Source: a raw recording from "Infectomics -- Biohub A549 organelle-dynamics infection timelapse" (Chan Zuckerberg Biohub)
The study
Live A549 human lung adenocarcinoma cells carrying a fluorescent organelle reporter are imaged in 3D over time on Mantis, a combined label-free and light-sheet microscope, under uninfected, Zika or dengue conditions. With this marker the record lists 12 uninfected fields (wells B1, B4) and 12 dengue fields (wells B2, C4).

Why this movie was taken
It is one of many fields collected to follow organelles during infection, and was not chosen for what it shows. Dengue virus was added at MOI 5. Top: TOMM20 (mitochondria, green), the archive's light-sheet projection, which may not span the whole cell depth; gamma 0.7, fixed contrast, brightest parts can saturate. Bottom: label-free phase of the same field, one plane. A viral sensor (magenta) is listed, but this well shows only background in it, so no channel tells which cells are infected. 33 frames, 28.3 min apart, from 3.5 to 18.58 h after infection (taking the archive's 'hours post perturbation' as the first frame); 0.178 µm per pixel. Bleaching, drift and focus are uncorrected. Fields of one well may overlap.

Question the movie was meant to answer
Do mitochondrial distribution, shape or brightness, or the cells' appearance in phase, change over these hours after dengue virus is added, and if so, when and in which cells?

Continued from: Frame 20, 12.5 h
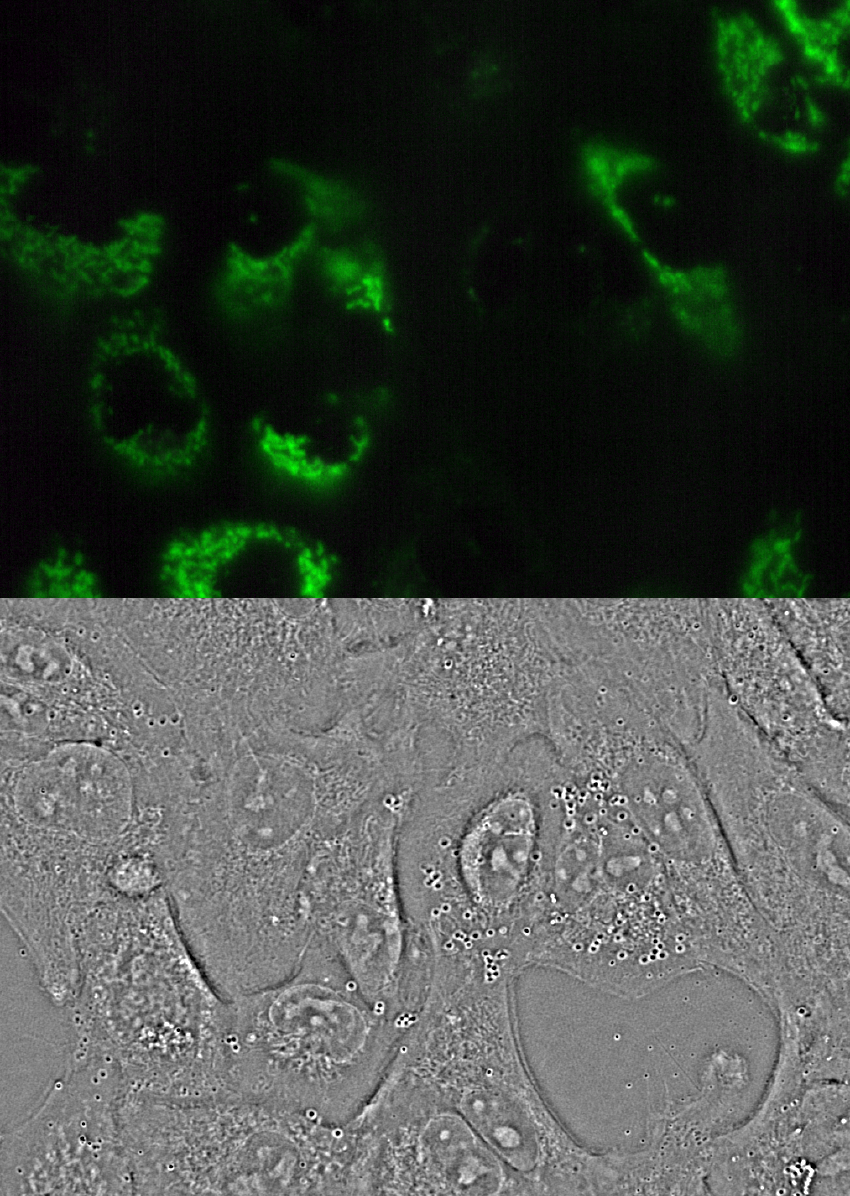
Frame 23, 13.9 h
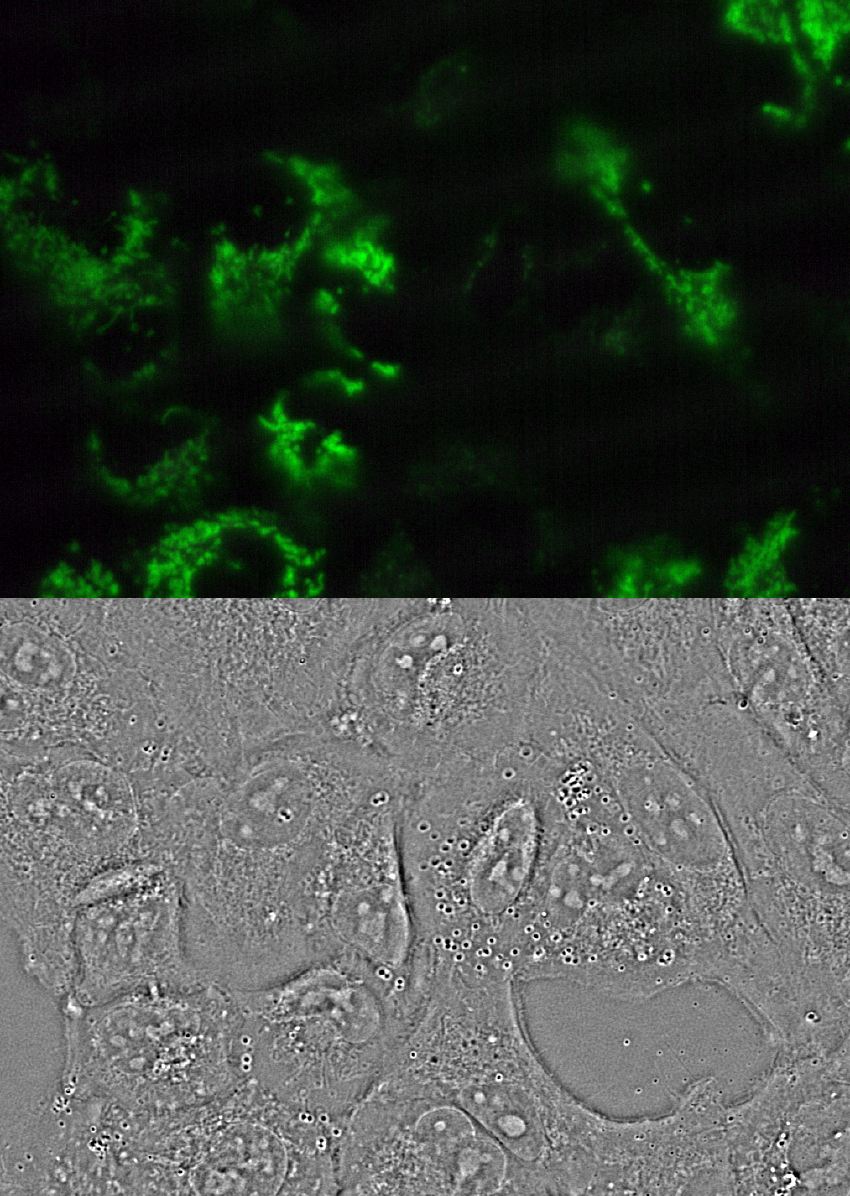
The left labelled cell divides, confirming the mitotic entry suspected at 12.5 h and giving this dengue-exposed well another completed division. At 12.9 h it is two rounded, joined bodies anchored by retraction fibres, each with separate TOMM20-marked rods around a dark centre, as in the central cell's division. By 13.4 h both daughters have flattened against a shared border, and by 13.9 h nuclei with nucleoli are visible. The rods looked evenly shared at first, yet the upper daughter now shows only faint mitochondria while the lower keeps a broad crescent with some longer threads; sampled depth could explain this better than loss. The corner cell regains a small nucleus with nucleoli by 12.9–13.4 h, which supports a division there too.

In the older sister pair, mitochondria no longer sit only at opposite poles: elongated pieces now run along the upper sister's nucleus and the lower sister's facing side, probably redistributed along interphase microtubules. The upper-right cell keeps its connecting file. The vesicle-filled cell keeps its bright nuclear rim and nucleoli as its refractile bodies spread. Mitochondria still change cell by cell, mostly with division, without a shared dengue-like shift.

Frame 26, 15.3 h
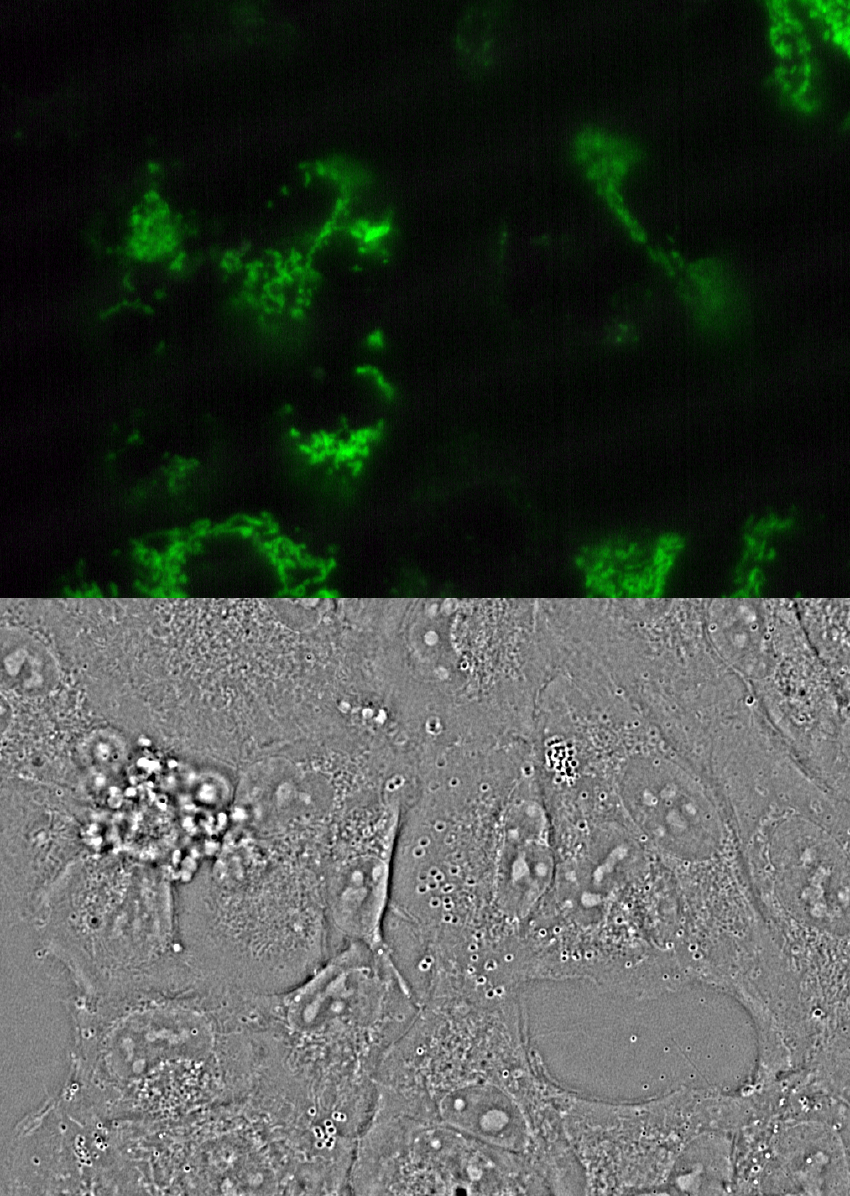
One labelled cell, just above the newest sister pair, appears to be dying. At 14.3 h it still has a nucleus with nucleoli and fine mitochondrial threads. By 14.8 h it has pulled in, with blebs at both ends and its mitochondria packed into a dense mass with a curved arm; by 15.3 h it is a heap of refractile blebs over one compact mitochondrial cluster. Actomyosin contraction probably drives this, as in apoptosis elsewhere. Blebbing alone fits cytokinesis too, but no paired bodies or partitioned mitochondria appear, so death is likelier. Dengue could contribute, but nothing shows this cell is infected, and uninfected cells also die.

The death is not shared. In the older pair, the lower sister's mitochondria draw together on the side away from its twin, while the upper sister narrows and trails retraction fibres. The lower-edge network shows longer threads, though sharper focus could explain this. The vesicle-filled cell loses its bright nuclear rim again with nucleoli intact, consistent with another re-spreading.

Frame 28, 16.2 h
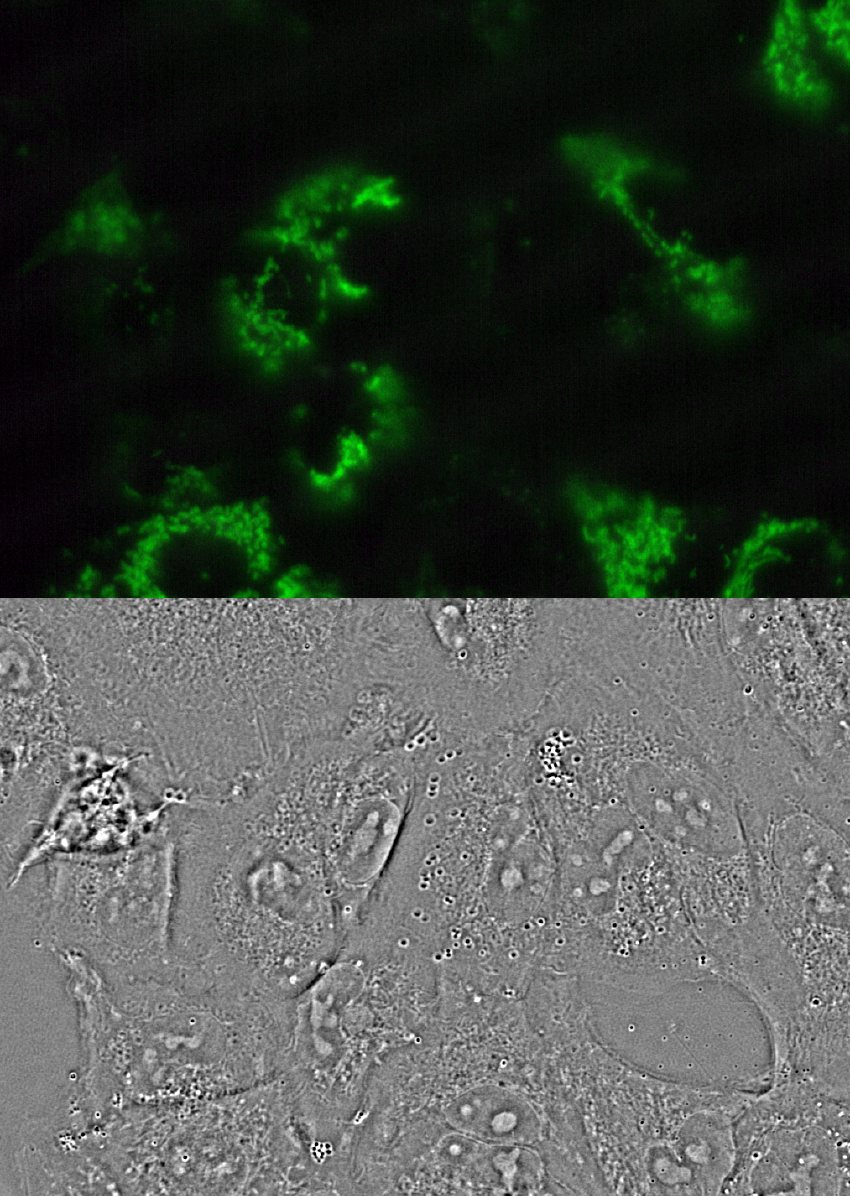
The cell that began dying collapses further, strengthening the death reading. Its blebs thin out at 15.8 h, and by 16.2 h a shrunken, dense, angular body remains, held by tapering attachments. TOMM20, a granular cluster before, becomes a haze filling that outline, which suggests mitochondrial disintegration, although mitochondria lying above the sampled depth would also blur. No paired cells emerge, which argues against cytokinesis.

Its right-hand neighbour survives and rearranges: its nucleus lies among its mitochondria by 15.8 h, where they form a dense mesh, and by 16.2 h they open into a ring around it. The older pair's upper sister resorbs its retraction fibres and broadens, while its twin's mitochondria shift from below the nucleus to its flank. Thin cytoplasm also advances into the right-hand gap.

In the lower-edge cell, threads give way to short granules by 16.2 h. Fission is possible, but several networks look blurrier, so neither this nor the earlier lengthening clearly indicates dengue.

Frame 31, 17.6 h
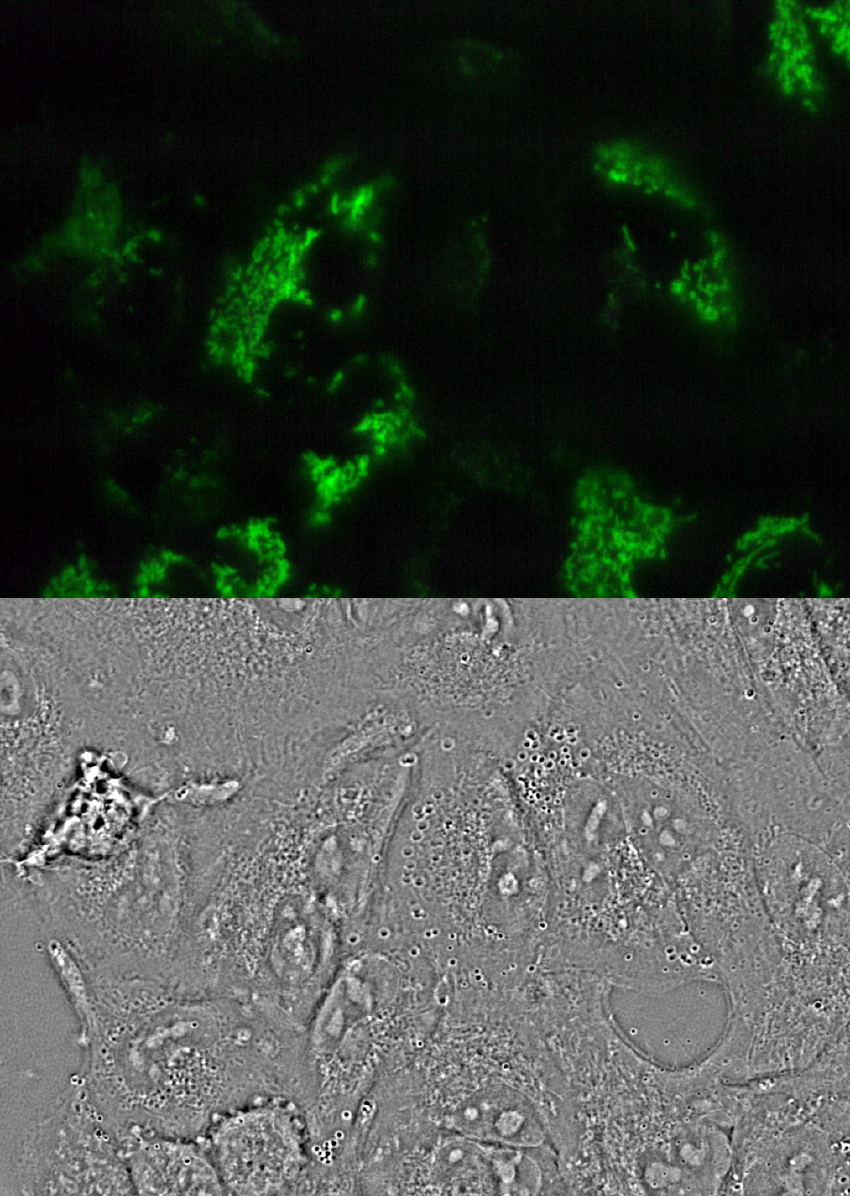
The labelled lower-edge cell divides. By 16.7 h it has a rounded, thick border and its TOMM20-marked mitochondria form a ring of separate rods around a dark centre. By 17.6 h two apposed bodies with blebbed margins each carry a crescent of rods, so both daughters inherit mitochondria. This changes the 16.2 h reading: its short granules were probably early mitotic fission rather than focus alone or a dengue effect.

The dying cell remains shrunken, with hazy TOMM20 and no re-spreading. In its right-hand neighbour, the nucleus shifts toward the older sisters and the mitochondrial ring opens into a dense band of short rods on the opposite side, without mitotic rounding.

The upper-right cell's long-lasting file breaks by 16.7 h, leaving a short segment attached to one group, and by 17.6 h mitochondria line the nucleus's other flank, probably redistributed along microtubules. Cells around the right-hand gap narrow it by about half, by crawling or actomyosin tension at its smooth rim. No shared dengue-linked shift appears.

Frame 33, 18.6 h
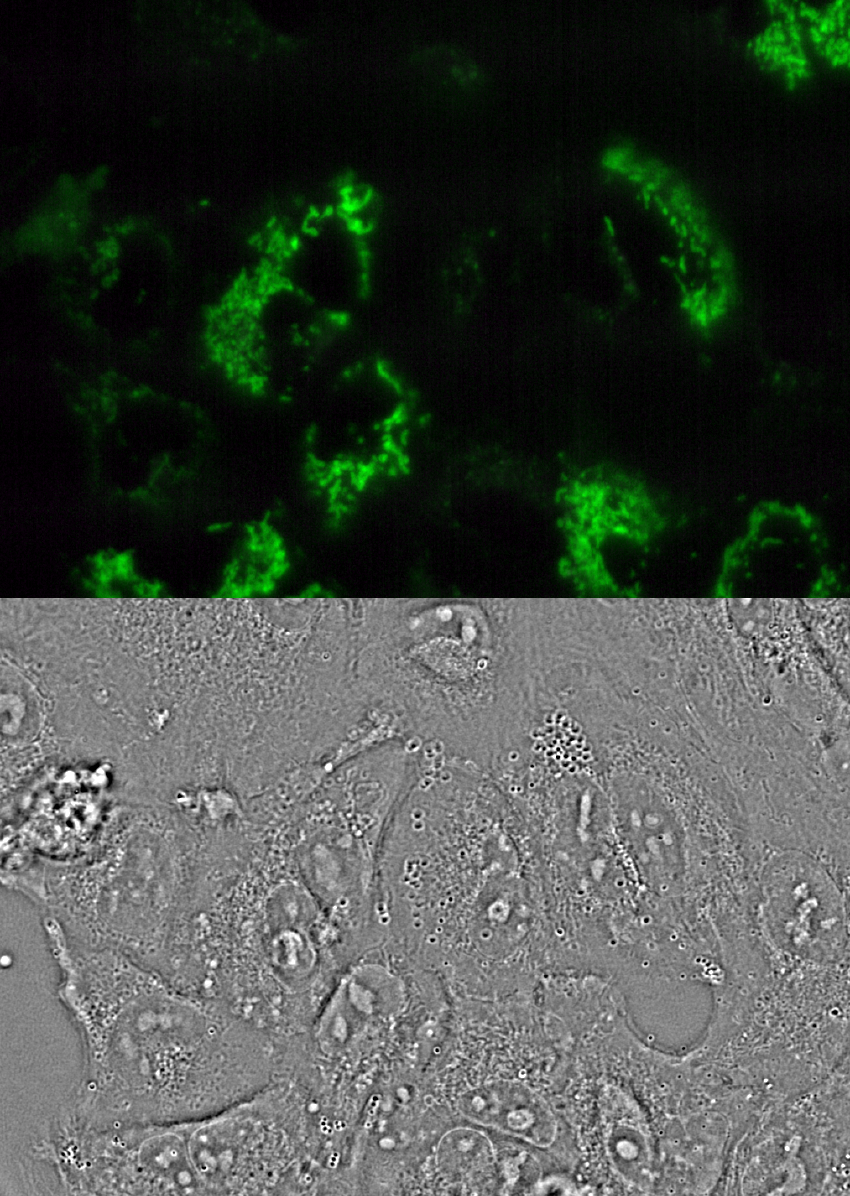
The lower-edge cell completes its division. By 18.1 h its daughters have lost their blebs and begun flattening, and by 18.6 h they lie side by side, with nuclei and nucleoli visible and TOMM20 clusters mainly toward their outer sides. This repeats the earlier daughters' recovery from mitosis.

The dying cell draws into a refractile heap and one tapering attachment breaks off as a fragment; TOMM20 stays diffuse, consistent with lost mitochondrial structure. Its right-hand neighbour also changes: by 18.1 h a compact, round, refractile body about 7 µm across lies within its nuclear region beside a smaller lobe with a nucleolus, and it persists at 18.6 h. The cell stays spread with its mitochondrial band, so this could be a folded or condensing nuclear lobe or an engulfed body rather than death.

The lower older sister's compact mitochondria spread by 18.6 h into an arc of short threads around a broader nucleus. In the upper-right cell, a new arc along the nucleus's outer flank rejoins the separated groups by 18.1 h, although the old file does not re-form. A thin lamella enters the right-hand gap.

Over the movie, four divisions were followed, two more were probable in the corner, and one cell probably died, but mitochondria never shifted together in one direction. That does not exclude a dengue effect: infected cells are unmarked, and later changes would be missed.

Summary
A549 cells crawl, contract and divide while motors probably move mitochondria along microtubules and fusion and fission remodel them; TOMM20 marks the outer membrane. In this dengue-exposed field, mitochondria repeatedly shifted between caps, crescents and rings around nuclei (3.5–8 h), mostly with cell reshaping. Four divisions were followed: an unlabelled upper-left cell (by 7.7 h), the central cell (9.6 h), the left labelled cell (12.9 h) and the lower-edge cell (17.6 h); two more were probable in the upper-right corner (4.9–5.9 and 11.5–12.9 h). In the three labelled divisions followed, mitochondria became separate rods around a dark centre, probably through CDK1- and DRP1-driven fission as known elsewhere (PMC11977278), and both daughters received some. The central cell's daughters regained nuclei and longer threads within about an hour. One labelled cell contracted and blebbed from 14.8 h, then shrank as its TOMM20 signal became diffuse (16.2–18.6 h), so it probably died. Neighbouring cells meanwhile spread into the bare gap, enclosed by 11.5 h and nearly filled by 18.6 h.

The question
The movie answers partly. Mitochondrial distribution and shape do change, but cell by cell: with division (9.6, 12.9 and 17.6 h), probable death (14.8–18.6 h), and motility throughout. No lasting, shared fragmentation, elongation, clustering or brightness change appears. Total TOMM20 signal and its fine texture fluctuate without a trend, and the texture overlaps that of two uninfected fields; a background drop at 12.5 h also occurs in other wells and is instrumental. In phase, most cells remain attached with intact nuclei and nucleoli. Division, rounding and gap closure occur in uninfected fields too.

Death is the change most worth following. Another field of this well held several persistent bleb heaps by 18.6 h, whereas three uninfected fields from one well showed none that persisted. However, one dengue field of another well (C4) showed none either, so a well effect is possible. In that field the viral sensor moved from cytoplasm to nuclei, its nuclear signal passing the cytoplasmic one at about 11–12 h. If the sensor reports infection, much of this movie covers active infection, but no individual change here, including the death, can be attributed to dengue: infected cells are unmarked and imaging ends at 18.6 h. In other work, impaired mitochondrial fusion in infected A549 cells was assayed at 24 h (PMC4696832).

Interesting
1. One vesicle-filled cell repeatedly contracts and re-spreads, its bright nuclear edge coming and going (7.3–15.3 h) while nucleoli persist. Contractility may pulse, or the nucleus may be lifted and indented. The cycling is fairly sure, the cause is not. Myosin reporters, a lipid-droplet dye and ROCK inhibition would test it.

2. In the upper-right cell beside the vesicle-filled pair, a file of mitochondria joins groups at opposite ends of the nucleus for about five hours (11.5–16.2 h) and breaks by 16.7 h; a new arc along the outer flank rejoins them by 18.1 h. A stable microtubule bundle may guide the file. The pattern is clear, the track is a guess. Tubulin labelling, brief nocodazole treatment and photoactivated mitochondria could test transport and continuity.

3. The enclosed gap has a smooth, concave rim and shrinks from about 1,100 µm² (11.5 h) to 620 (15.3 h) and 150 (18.1 h), while thin lamellae enter it. Crawling and an actomyosin cable may share closure. Closure is certain, the cable speculative. Actin and myosin imaging, rim laser cuts and Arp2/3 inhibition would separate them.

